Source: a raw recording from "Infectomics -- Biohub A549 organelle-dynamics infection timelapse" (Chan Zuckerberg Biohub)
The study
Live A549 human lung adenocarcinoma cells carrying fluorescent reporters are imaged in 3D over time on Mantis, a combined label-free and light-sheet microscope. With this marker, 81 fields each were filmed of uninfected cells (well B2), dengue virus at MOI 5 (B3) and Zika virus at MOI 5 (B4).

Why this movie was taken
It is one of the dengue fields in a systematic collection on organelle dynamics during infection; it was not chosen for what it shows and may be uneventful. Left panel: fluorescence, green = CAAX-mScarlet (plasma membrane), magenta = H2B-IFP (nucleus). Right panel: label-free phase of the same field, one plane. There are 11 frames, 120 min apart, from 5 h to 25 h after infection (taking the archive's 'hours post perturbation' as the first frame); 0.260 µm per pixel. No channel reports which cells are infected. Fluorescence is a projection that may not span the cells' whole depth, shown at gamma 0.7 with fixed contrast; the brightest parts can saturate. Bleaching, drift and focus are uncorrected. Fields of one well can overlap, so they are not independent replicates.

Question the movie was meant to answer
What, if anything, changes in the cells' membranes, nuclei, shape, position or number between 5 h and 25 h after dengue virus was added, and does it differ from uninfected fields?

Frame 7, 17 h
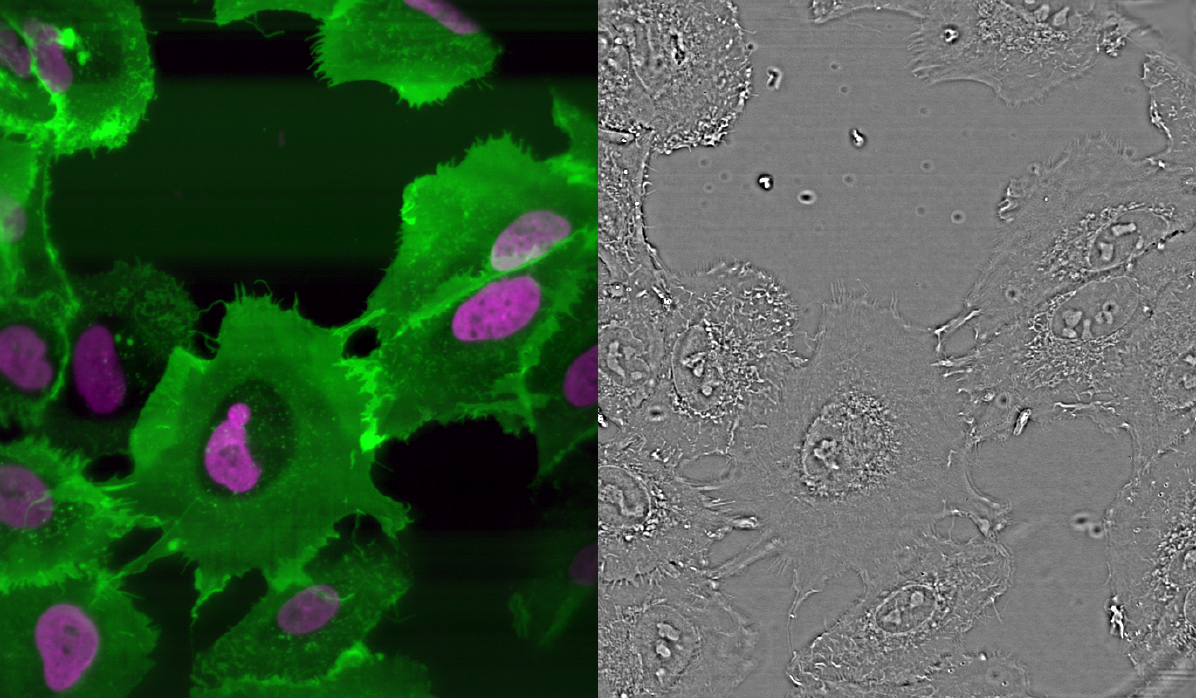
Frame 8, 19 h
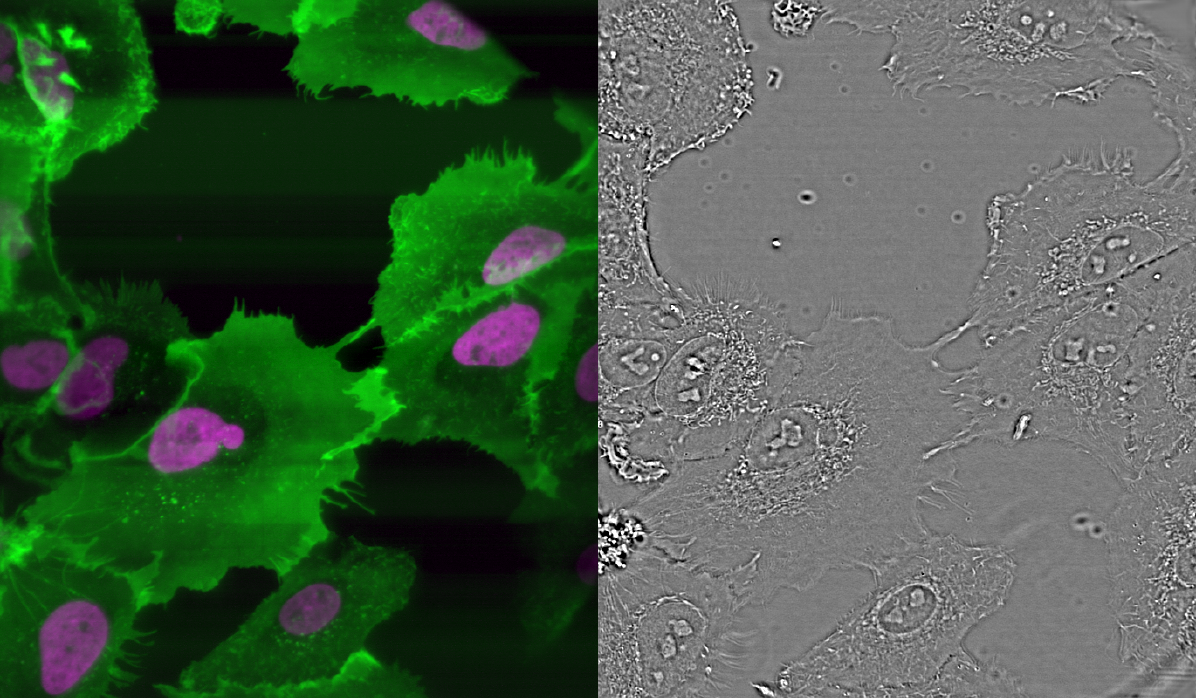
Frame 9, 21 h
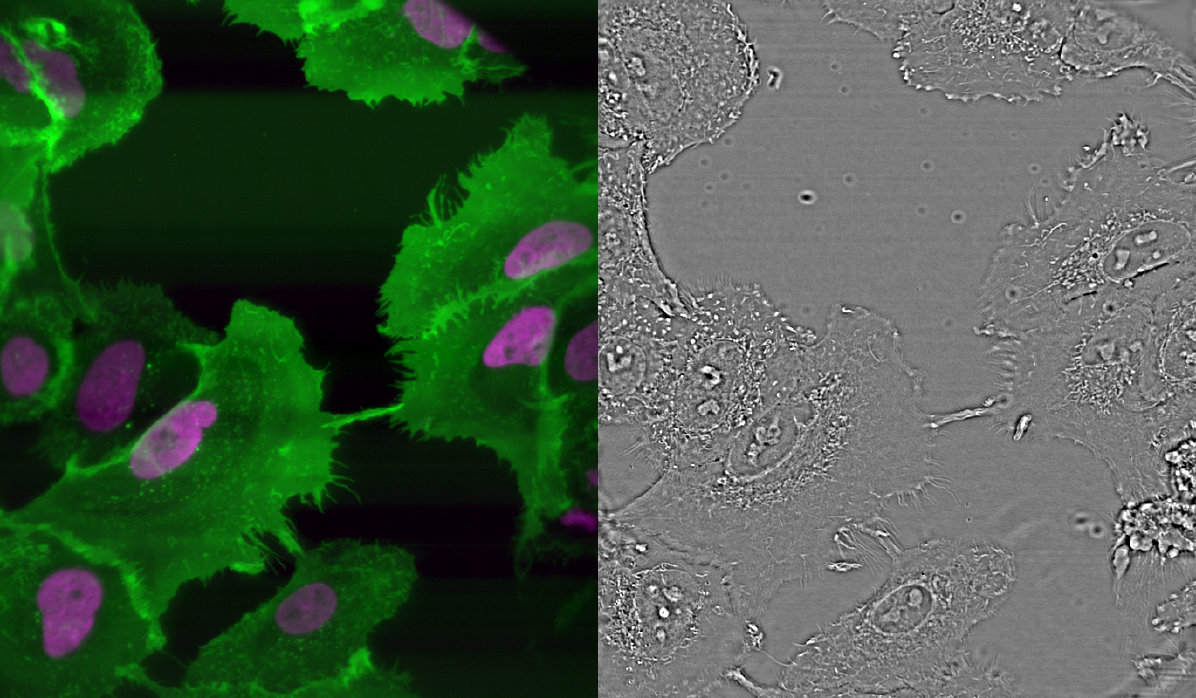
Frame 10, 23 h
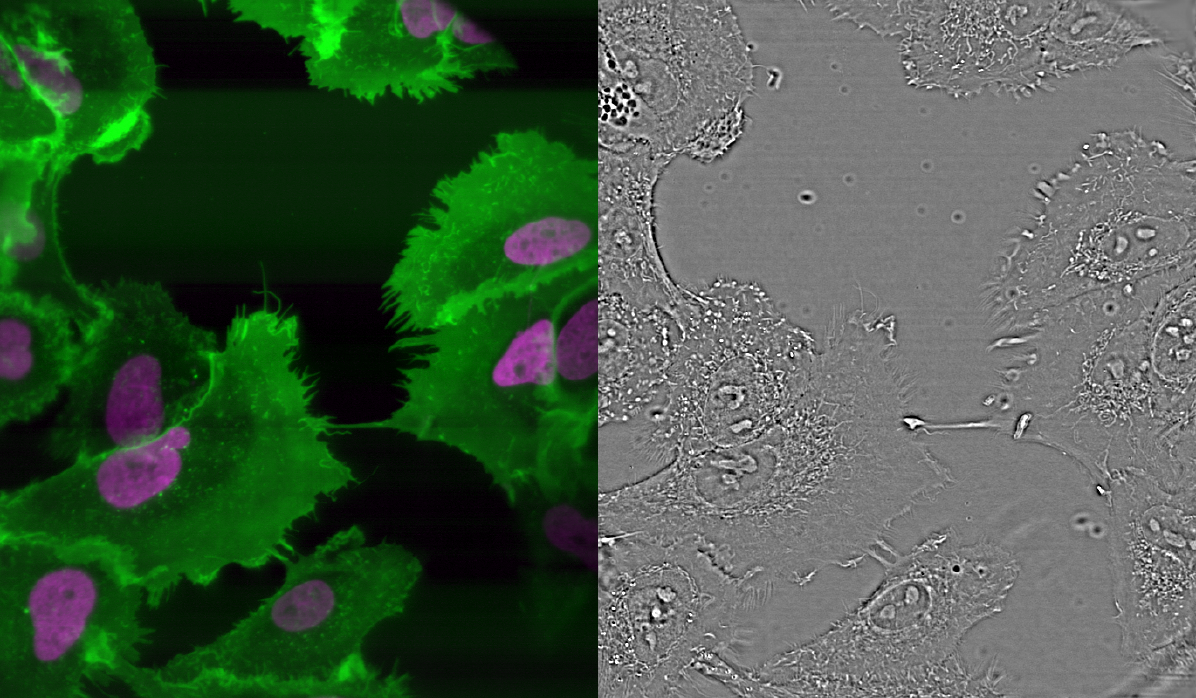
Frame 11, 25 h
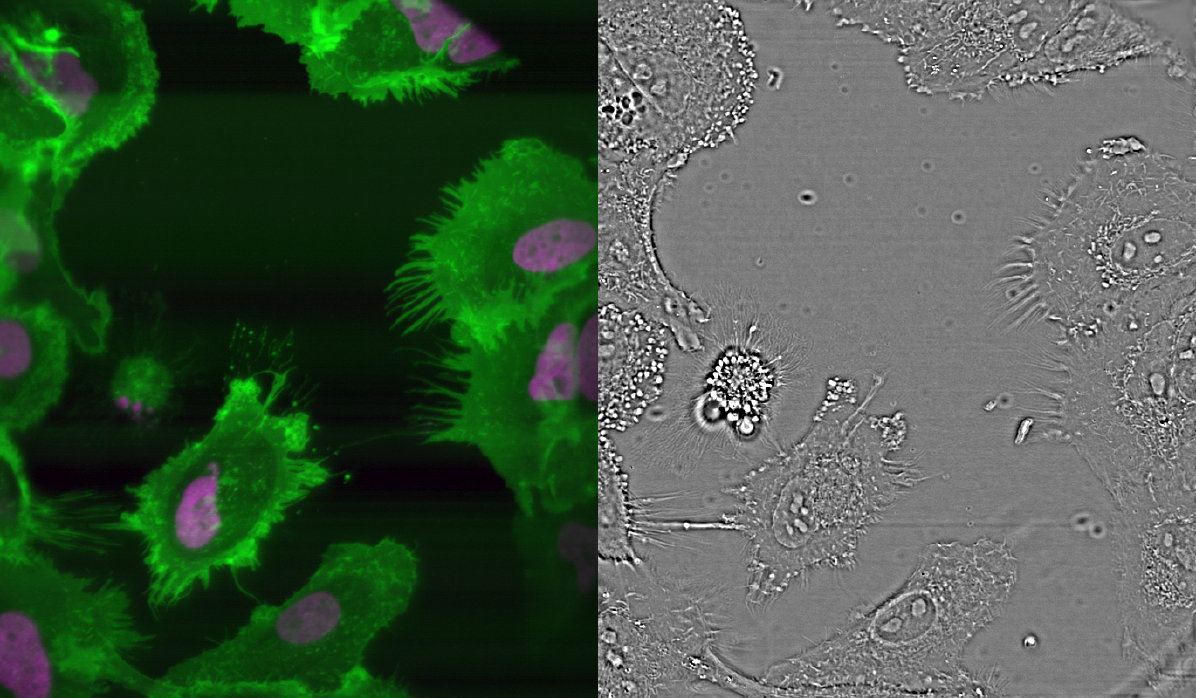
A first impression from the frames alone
Both islands withdraw in the last interval, including cells not touching the dying cell. Seen: by 25 h the budded cell has lost most of its lamella, the daughters' facing edges are combed into fibres, and left-hand cells trail long fibres. Immobile particles in phase show this is not drift. The daughters are separated from the dead cell by the gap, so loss of one neighbour does not readily explain their retreat. The notes say compared uninfected fields kept gaining cover. Inference: a shared fall in adhesion or rise in contractility, from infection, a secreted factor, light or medium. Daughter withdrawal had begun by 21-23 h, before visible death, so timing may differ between cells.

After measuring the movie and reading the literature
Cells on both sides of gap pull back
In one dengue-exposed field, a cell beside a dying neighbour shrank by about half while two cells across a gap drew back 4 to 12 micrometres, but those cells had been joined to the shrinking cell by a thin bridge, so a field-wide signal is not needed to explain this single event.

What is missing comes first: infection, tension and the order of events inside the last two hours cannot be tested here, and no uninfected field of matching sparseness was available. What follows rests on one event in one movie.

Between 23 and 25 h a dim cell in the left island dies. In the same interval the neighbour with the budded nucleus falls from about 3220 to 1660 µm² and leaves beaded remnants on the glass, and two daughter cells across the gap draw back 4.4 and 12 µm behind combs of fibres. The stage did not move, and the single-plane phase shows the same retreat, so the fluorescence projection did not create it. Cover drops from 67 to 62%. The first reader saw this correctly.

The premise of the interpretation does not hold. The daughters were not isolated. They touched the budded cell broadly from about 13 to 19 h, a taut bridge joined them at 21 and 23 h, and a broken thread remains at 25 h. The last retreat is largest near the bridge and fades up the upper daughter. Top cells hold their edges; the bottom cell shrinks slightly, within its earlier range. I favour a connected chain: one member dies, the next collapses, the former partner recoils. Paired retreat after a contact breaks is known in haemocytes, as is a dying A549 cell leaving a footprint.

Several measurements speak against that. The daughters lost 416 µm² already at 19-21 h, nearly as much as in the last interval, and part of this was a free edge away from the bridge. The base of the bridge may exaggerate the retreat nearest it.

Does dengue matter? Normalised to free edge, this field retreats by 1.16 µm in 23-25 h, while the other dengue field with ample edge (006001), two uninfected fields and one Zika field advance. Dengue 001007 loses cover around dead cells but had almost no free edge, so it does not repeat the finding. One uninfected field dipped by 0.94 µm at 19-21 h on a very short edge. Bright phase granules do rise late in 3 of 3 dengue fields and little in 2 uninfected, but Zika rises as well, dead cells are included and focus is uncontrolled; this is a lead, not a demonstration.

A field-wide secreted, light or medium signal is the weakest reading, because cells in the same field did not respond. No paper accompanies the record, and the few searches found no such report. The observation stands; its likeliest meaning is ordinary retraction around a death.

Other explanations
1) Each cell failing on its own as infection advances (about 20%). For: bright phase granules per 1000 µm² cover rise in the last interval in 3 of 3 dengue fields (13.1 to 21.0, 11.4 to 24.1, 15.3 to 22.9) against 9.2 to 8.8 and 11.8 to 14.0 in 2 uninfected; Zika rises gradually (19.5 to 23.1). Daughters' early retreat fits too. Against: daughters are not visibly granular, the count includes dead cells, focus is uncontrolled, and dengue 006001 gains granules without net retraction. 2) Ordinary edge turnover or moving away after contact (about 15%). For: losses of 2.4-6.4% per interval throughout, combed edges at 9 h after division, daughters' loss of 416 µm² at 19-21 h, and an uninfected field that dips to -0.94 µm per µm edge at 19-21 h on a 69 µm edge. Against: the largest loss and lowest net advance of this movie coincide with the death. 3) Shared secreted factor, light or medium (about 5%). Against: top cells do not withdraw and fields filmed alike do not lose edge. 4) Drift, focus, bleaching: drift excluded; bleaching cannot remove cover in phase; focus may affect granules.

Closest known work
Nearest: PMC4398973 (passages read): colliding Drosophila haemocytes build lamellar tension through a contact and retract together on separation. Same: paired retreat of former partners. Differs: cell type, seconds-to-minutes scale, tension measured there, no death. PMC12528690 (passages read): dying cells retract and leave membrane footprints, including influenza-infected A549 at 19-24 h; same cell line and timing as the dead cell here, another virus, and not about living neighbours. PMC8321853 (passages read): RSV raises RhoA and phospho-myosin and slows airway wound closure through firmer anchoring; another virus and cell line. PMC2045667 (passages read): dengue in A549 triggers the unfolded protein response and discusses apoptosis; no neighbour retraction. Left as new: only one example in dengue-exposed A549; no new mechanism.

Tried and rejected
Two versions of the phase-granule count returned only zeros because of a filter fault and were discarded; the per-frame version works. Green-only cover is unreliable because background is banded and dim cells fall below threshold, so phase cover was used. The first lower-daughter edge measure was spoiled by holes in the mask and redone. Automatic area of the budded cell merged neighbours in frames 8-10 and was replaced by hand outlines. Loss per free edge in 001007 (-30 µm) is meaningless on a 44 µm edge. Lower daughter's nucleus merges with its neighbour in frames 10-11, so its whole-cell movement is not measured. A third uninfected field could not be opened.

The projection or excerpting could alter fluorescence edges and fine fibres, but cover loss and fibres also appear in the single-plane phase. Tests still missing: minutes-scale filming, laser cutting of the bridge, viral antigen, and density-matched uninfected fields.

